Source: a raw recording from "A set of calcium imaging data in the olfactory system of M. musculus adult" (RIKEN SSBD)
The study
The authors use in vivo two-photon GCaMP imaging in adult mice to record sensory neurons, their axon terminals in glomeruli, and mitral/tufted cells, comparing activity during nasal airflow and during odors at several dilutions.

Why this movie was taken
It is one recording of many, not chosen for what it shows. The mouse is tracheotomized, with artificial sniffing, one cycle per 0.6 s (inferred). GCaMP3 (brighter when calcium rises) is in mitral/tufted cells, probably dendrites in glomeruli (inferred; nothing is labeled in the frames). Odor: valeraldehyde 1:100 (inferred from the file label) for 12 s; onset about 55 s, so end about 67 s, is inferred from other trials, not recorded. Both panels show the same 509 x 24 µm strip, 0.66 µm per pixel before 3x enlargement. Top: fluorescence, gray. Bottom: dF/F against the 48-53 s mean: black no change, red +30%, yellow +80%, white +150% or more, blue -25%, cyan -50%; 4 µm blur, offset not subtracted. 264 frames, 0.106 s apart, each averaging 3 scans; 48.0-75.9 s of 81 s. Motion and bleaching are uncorrected.

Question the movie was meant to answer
Does calcium signal in this strip change with the sniff cycle or around the odor period, and if so where, when and in which direction?

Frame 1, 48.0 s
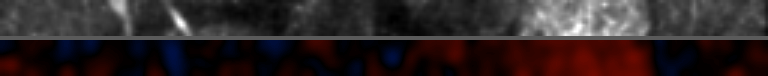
Mitral and tufted cells are the output neurons of the olfactory bulb. Each typically sends a primary dendrite into one glomerulus, where its tuft receives glutamate from sensory axons that share one odorant receptor, while local interneurons excite or inhibit the tuft. Calcium enters through synaptic receptors and voltage-gated channels, so GCaMP3 reports input and spiking together, smoothed over a few hundred milliseconds. Sensory neurons can also respond to airflow itself, so artificial sniffing may drive a glomerulus without odor. The experiment asks how that airflow rhythm changes when valeraldehyde arrives, probably about 7 s from now.

One domain roughly 90 µm wide, a plausible size for a glomerulus, glows with mottled, densely packed neuropil, probably intermingled dendritic tufts. Thin bright processes elsewhere in the strip are probably dendrites, and the dim stretches between may hold unlabeled interneurons, glia or vessels.

The system is in its pre-odor state, yet this domain already sits modestly above its own 48–53 s mean, almost as a unit and with a sharp edge against its quiet neighbor. Tufts sharing one input would rise together like this, so it may be catching a sniff-driven peak; spontaneous activity or slow bleaching could also explain it, and one frame cannot decide.

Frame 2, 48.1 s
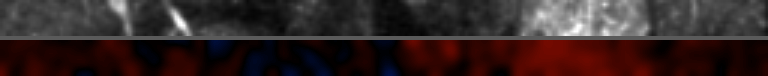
The glomerulus-like domain stays modestly above its 48-53 s mean, so its calcium has outlasted a single 0.1 s frame. That fits GCaMP3, whose signal fades over hundreds of milliseconds, and tufts still receiving or integrating shared input. The flank that lagged in the first frame has now come up by several percent, leaving the domain more even, while the opposite side has hardly changed.

The neuropil on both sides is also faintly higher, so the border looks less sharp than I described. Weak airflow drive to several glomeruli could do this, as could out-of-focus light from the active tufts or a small brightness or focus shift across the strip. The step is close to frame-to-frame flicker, so I would not call it a new response. Odor is probably still about 7 s away. The test for sniff drive is whether this domain falls and rises again about every 0.6 s.

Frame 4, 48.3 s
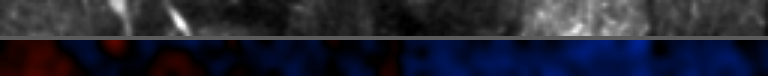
The glomerulus-like domain has lost calcium signal quickly, passing from roughly 13% above its mean, through about the mean, to about 8% below within 0.2 s. That supplies the falling half of the sniff test: if airflow drives these tufts, sensory input would wane between inhalations, calcium would be pumped out, and local inhibition might hasten the fall. Slow bleaching cannot explain so fast a drop.

The decline is not confined to this domain. Dim neuropil on both sides falls with it by a smaller amount, while tissue at the opposite end of the strip, including the bright processes, stays slightly raised. Several glomeruli could share the airflow rhythm. The fall is brisk but within GCaMP3's reach, since its half-decay after a short spike train is about 0.2 s in cortical slices (PMC3465963). Such breadth would also suit a small focus shift from breathing or pulse. The bright processes hold their positions, which argues against sideways motion only. A rebound near 48.6 s would support a 0.6 s rhythm, though not its neural origin.

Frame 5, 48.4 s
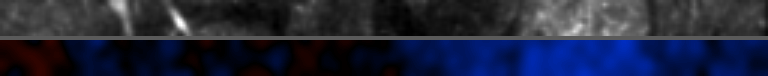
The glomerulus-like domain is still losing calcium signal, but the fall has begun to slow. Its neuropil drops another 7 points or so, to about 15% below its mean, while the edge facing the middle of the strip, which lagged slightly at 48.3 s, has now caught up. The tufts therefore look more uniformly low, as expected if they share a pause in sensory input and clear calcium together, perhaps with help from periglomerular inhibition.

The dip does not stop at the domain's border. The dim neuropil on its inner side has deepened to about 10% below its mean, and the far flank to about 7% below, so both are falling in step with the domain but by less. Neighboring glomeruli driven by the same inhalation could produce that, and so could tissue tilting slightly through focus with breathing or pulse, since the dim stretch shows no obvious tufts of its own. The bright processes, until now slightly raised, only begin to slip here, so not everything in the strip moves together. The domain has not yet rebounded, so the 0.6 s rhythm remains untested.

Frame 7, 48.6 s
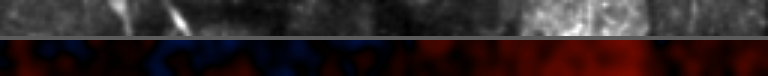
The glomerulus-like domain has rebounded, as the sniff hypothesis predicted. Its calcium signal climbs from about 15% below its mean to just under the mean, then to roughly 10% above, all within 0.2 s. High at 48.0-48.1 s, low at 48.3-48.4 s and high again now, it has completed about one 0.6 s cycle before odor. Airflow could do this by exciting its sensory axons once per inhalation, so that glutamate depolarizes the shared tufts and calcium enters together. The neuropil rises almost as a unit, which fits common input.

The dim neuropil on the inner side rises too, and the far flank more weakly, while the neuropil at the opposite end barely changes, which rules out a uniform brightness change. The two bright processes make a small dip of their own, about 5% below their mean at 48.5 s, and so reach their low roughly 0.1 s after the domain. Dendrites with a later sniff latency would do that more readily than one rigid tilt through focus, although motion is not excluded. One cycle cannot establish a rhythm; the next trough should come near 49.0 s.

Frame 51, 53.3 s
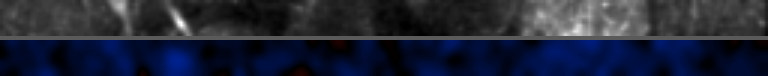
The mitral/tufted tufts are still cycling about their pre-odor level, with no sign yet of a sustained response. Cycle after cycle the glomerulus-like domain swings about 12% above and below its mean with a period of 0.60 s. In the latest one it climbs from about 12% below to roughly 11% above within 0.2 s, sinks to about 15% below over the next 0.3 s, and is now partly recovered. Such regularity fits airflow driving its sensory axons once per inhalation; in other anesthetized mice most tufted cells and some mitral cells lock to the sniff in the same way (PMC7378796). The similar troughs suggest little bleaching or adaptation.

As the signal falls, the outer half runs only a few points ahead of the inner half, so the two behave as one unit. The dim inner patch and the far flank cycle in step with them at roughly half the size, while the two bright processes peak about 0.1 s later, perhaps because their cells receive later or slower drive. The neuropil texture keeps its pattern and position between high and low phases, which argues against sideways motion, although a small shift in depth through such even tissue would be hard to see.

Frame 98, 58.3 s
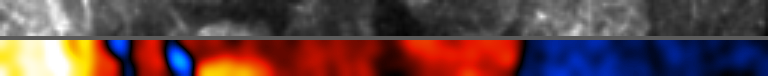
Valeraldehyde has probably arrived, because mitral/tufted excitation switches on abruptly at about 55.1 s. The neuropil at the end farthest from the original domain passes 90% above baseline within 0.3 s and reaches about 130% within 1 s, over some 60 µm, and stays there. A dome-shaped domain nearby responds in bursts, swinging between about 40% and 70% with every sniff, as expected if its sensory axons fire mainly while odor is being drawn in. The dim patch beside the original domain, until now cycling weakly, also rises to 15-40% above baseline and still cycles, up to a sharp border.

Beyond that border the original domain goes the other way. Over about 2 s its cycle sinks to between roughly 7% and 25% below its mean, losing more from its peaks than its troughs, and each peak comes nearly 0.1 s earlier. Inhibition recruited by the active glomeruli, arriving late in each sniff, would probably cut the airflow response short in this way; short axon cells are known to inhibit mitral and tufted cells in other glomeruli (PMC6565375). The far flank falls about 10% too.

The two bright processes are slower. One first rises by about 20%, then from about 56 s both lose calcium for 2 s, ending 20-40% down, more than that in the fluorescence itself. They keep their width and position, which favors suppression over movement out of focus.

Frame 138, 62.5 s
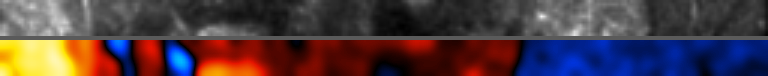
Mitral/tufted excitation is fading in the recruited glomeruli, although valeraldehyde is probably still flowing. The farthest neuropil has slipped from about 115-130% to roughly 80-100% above baseline. The dome-shaped domain still fires once per sniff, with a swing as large as before, but its whole cycle has dropped by about 10-15 points. The dim patch, which had ridden at about 15-35%, now cycles between near baseline and about 20%.

Sensory neurons may be adapting, their terminals may release less glutamate under GABA and dopamine feedback, or interneurons may be restraining the tufts. Other work points both ways: habituation to a 30 s odor was traced to the sensory periphery (PMC4585128), whereas with repeated odor the bulb's output declined more than its input (PMC8474650). Calcium in these dendrites cannot separate these. Uniform bleaching fits poorly, because the original domain has changed much less, still cycling from about 7% to 25% below its mean.

That domain and the two dimmed processes stay suppressed, so if neighboring activity inhibits them, inhibition has not weakened in step with excitation. The domain's sniff peaks also still come early, slightly ahead of the dim patch with which they coincided before odor.

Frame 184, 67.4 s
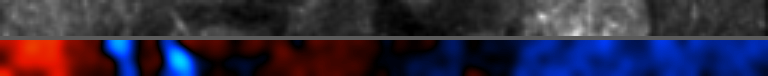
Valeraldehyde drive has probably just ended, because the recruited tufts are losing calcium far faster than before. Between 62.5 and 66.8 s their excitation only sagged, with the farthest neuropil slipping to about 75% above baseline and the dome-shaped domain still firing each sniff to about 50%. From 66.9 s the dome's usual fall simply continues, and the burst due near 67.3 s does not come; it reaches baseline by 67.4 s. The farthest neuropil falls more slowly, to about 27%, halving in roughly 0.4 s. As odorant leaves the receptors, sensory glutamate release should stop and the tufts should clear calcium. The half-fall is somewhat longer than GCaMP3 alone needs, so odor clearance or lingering activity may contribute.

The original domain still completes a cycle meanwhile, rising from about 23% below its mean to about the mean, then sinking again. The inhalation that probably lifts it does not renew excitation in the recruited glomeruli, so the collapse is neither an ordinary sniff trough nor strip-wide dimming.

Suppression may be starting to lift in that domain, because this peak is about 6 points higher than those during odor. The two processes show no such recovery and remain about 35-40% dim, so inhibition of their cells could outlast odor.

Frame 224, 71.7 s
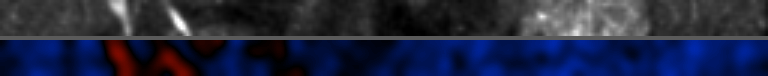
The suppressed cells have recovered and the recruited glomeruli have gone quiet, so mitral/tufted output is returning toward its airflow-paced state about 5 s after probable odor offset. The two bright processes stay dark for about a second after the excitation collapses, then climb over the next 2 s, partly in sniff-sized steps, and now range from near baseline to about 20% above. Bleaching cannot reverse like that, and a one-way focus drift fits poorly. Inhibition during odor, then a slow release with perhaps some rebound firing, is the likelier account; their unchanged width and position weaken a reversible focus shift.

The original domain cycles from about 22% below its mean to about the mean, then falls to about 11% below within 0.2 s. Its swing is almost as large as before odor and its peaks have shifted back toward their earlier timing, so airflow drive has regained its hold. The whole cycle still sits 5-10 points low, as lingering suppression or mild bleaching would leave it.

The farthest neuropil and dome-shaped domain, formerly excited, now sit roughly 7-8% below baseline, and the flank beyond the original domain about 5-13% below. The middle of the strip is only 3-4% low, so uneven adaptation or inhibition probably adds to any bleaching.

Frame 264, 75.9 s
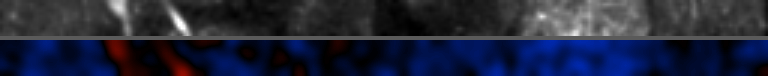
The mitral/tufted tufts have settled back into airflow-paced cycling, about 9 s after probable odor offset, with no renewed response. The original domain falls to about 18% below its mean, climbs to roughly 5% above within 0.3 s, then drops back to about 12% below over the next 0.2 s. That swing nearly matches the pre-odor one but sits about 5 points lower, as mild bleaching or slight lingering inhibition would produce. The flank beyond it, about 10% low during odor, has come back to cycling near its baseline, so the loss there was not bleaching.

The inner dim patch starts to recover slightly before the domain, across a sharp border, by about 0.05 s on average since odor ended. Before odor the two cycled in step, so this is not simply a fixed difference in sniff latency; the odor may have left a change in one glomerulus's drive or inhibition. One rigid focus shift would not separate them.

The two processes cycle again, one about 10% above baseline on average and the other nearly back to it, with brief peaks near 20%. The formerly excited neuropil stays about 6% low. Overall, odor probably excited some glomeruli and suppressed other cells reversibly, while the sniff rhythm continued throughout.

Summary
Mitral and tufted tufts receive glutamate from odor-sensing axons while local interneurons restrain them; GCaMP3 reports the resulting calcium. Before odor (48.0-55.0 s), the brightest glomerulus-like domain cycled about 12% above and below its mean every 0.60 s, suggesting airflow-driven input. The dim patch beside it and the far flank cycled in step, and two bright processes about 0.1 s later.

At about 55.1 s, matching the inferred valeraldehyde onset, the farthest neuropil rose abruptly. It stayed beyond 100% above baseline until about 60 s, then sagged toward 60-80%. A dome-shaped domain fired once per sniff, from about 40% to 70% at first. Meanwhile the original domain kept cycling, but lower and with earlier peaks, and two bright processes lost calcium over 2 s to end 30-40% down.

From about 66.9 s the excited neuropil lost calcium within roughly 1-1.5 s, consistent with odor leaving the receptors. The processes recovered between about 68 and 70.5 s. By 71.7 s the excited neuropil lay slightly below baseline. Cycling continued in the original domain to 75.9 s.

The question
Yes to both parts, with the cause of the cycling inferred. Odor-period changes are clear: the farthest neuropil, dome-shaped domain and dim patch rise from 55.1 s and collapse from about 66.9 s, while the original domain sinks by about 14 points, the far flank by about 10, and the two processes dim and later recover. Three repeat trials of this field show the same excitation and the same shift in the domain.

Sniff-timed change is regular at 0.60 s in the original domain, dim patch, flank and processes before odor, and in the dome-shaped domain almost only during odor. Rhythmic motion is a poor explanation, because the domain's texture does not shift or blur with the cycle, regions peak at different times, and odor changes those times. Without a recorded sniff trace, the link to airflow and the odor times remain inferred.

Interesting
1. The original domain's sniff peaks come about 0.07-0.1 s earlier during odor, while the flank's timing moves by no more than about 0.02 s, and they return over a few seconds afterward. This recurs in all four trials. Inhibition from excited glomeruli may truncate each airflow response, or valeraldehyde may act weakly on its own receptor. Confident in the shift, not in its cause; a recorded airflow trace, imaging of its sensory axons and local GABA receptor block would test it.

2. The two processes dim more than a second after odor onset and recover more than a second after its end, with unchanged width and position. In one of the repeats one process dims as usual while the other, about 40 µm away, stays bright, which argues against a shared focus shift. Slow lateral inhibition followed by release is likely. Moderate confidence; a calcium-insensitive marker and GABA receptor block would test it.

3. The dome-shaped domain is strongly sniff-locked from the first odor sniffs, whereas the farthest neuropil carries only a shallow 0.6 s ripple, from about 6% of its response early to about 13% late. Strong, near-saturating input may hide the rhythm until it adapts. Low confidence in the cause; lower odor dilutions would test it.

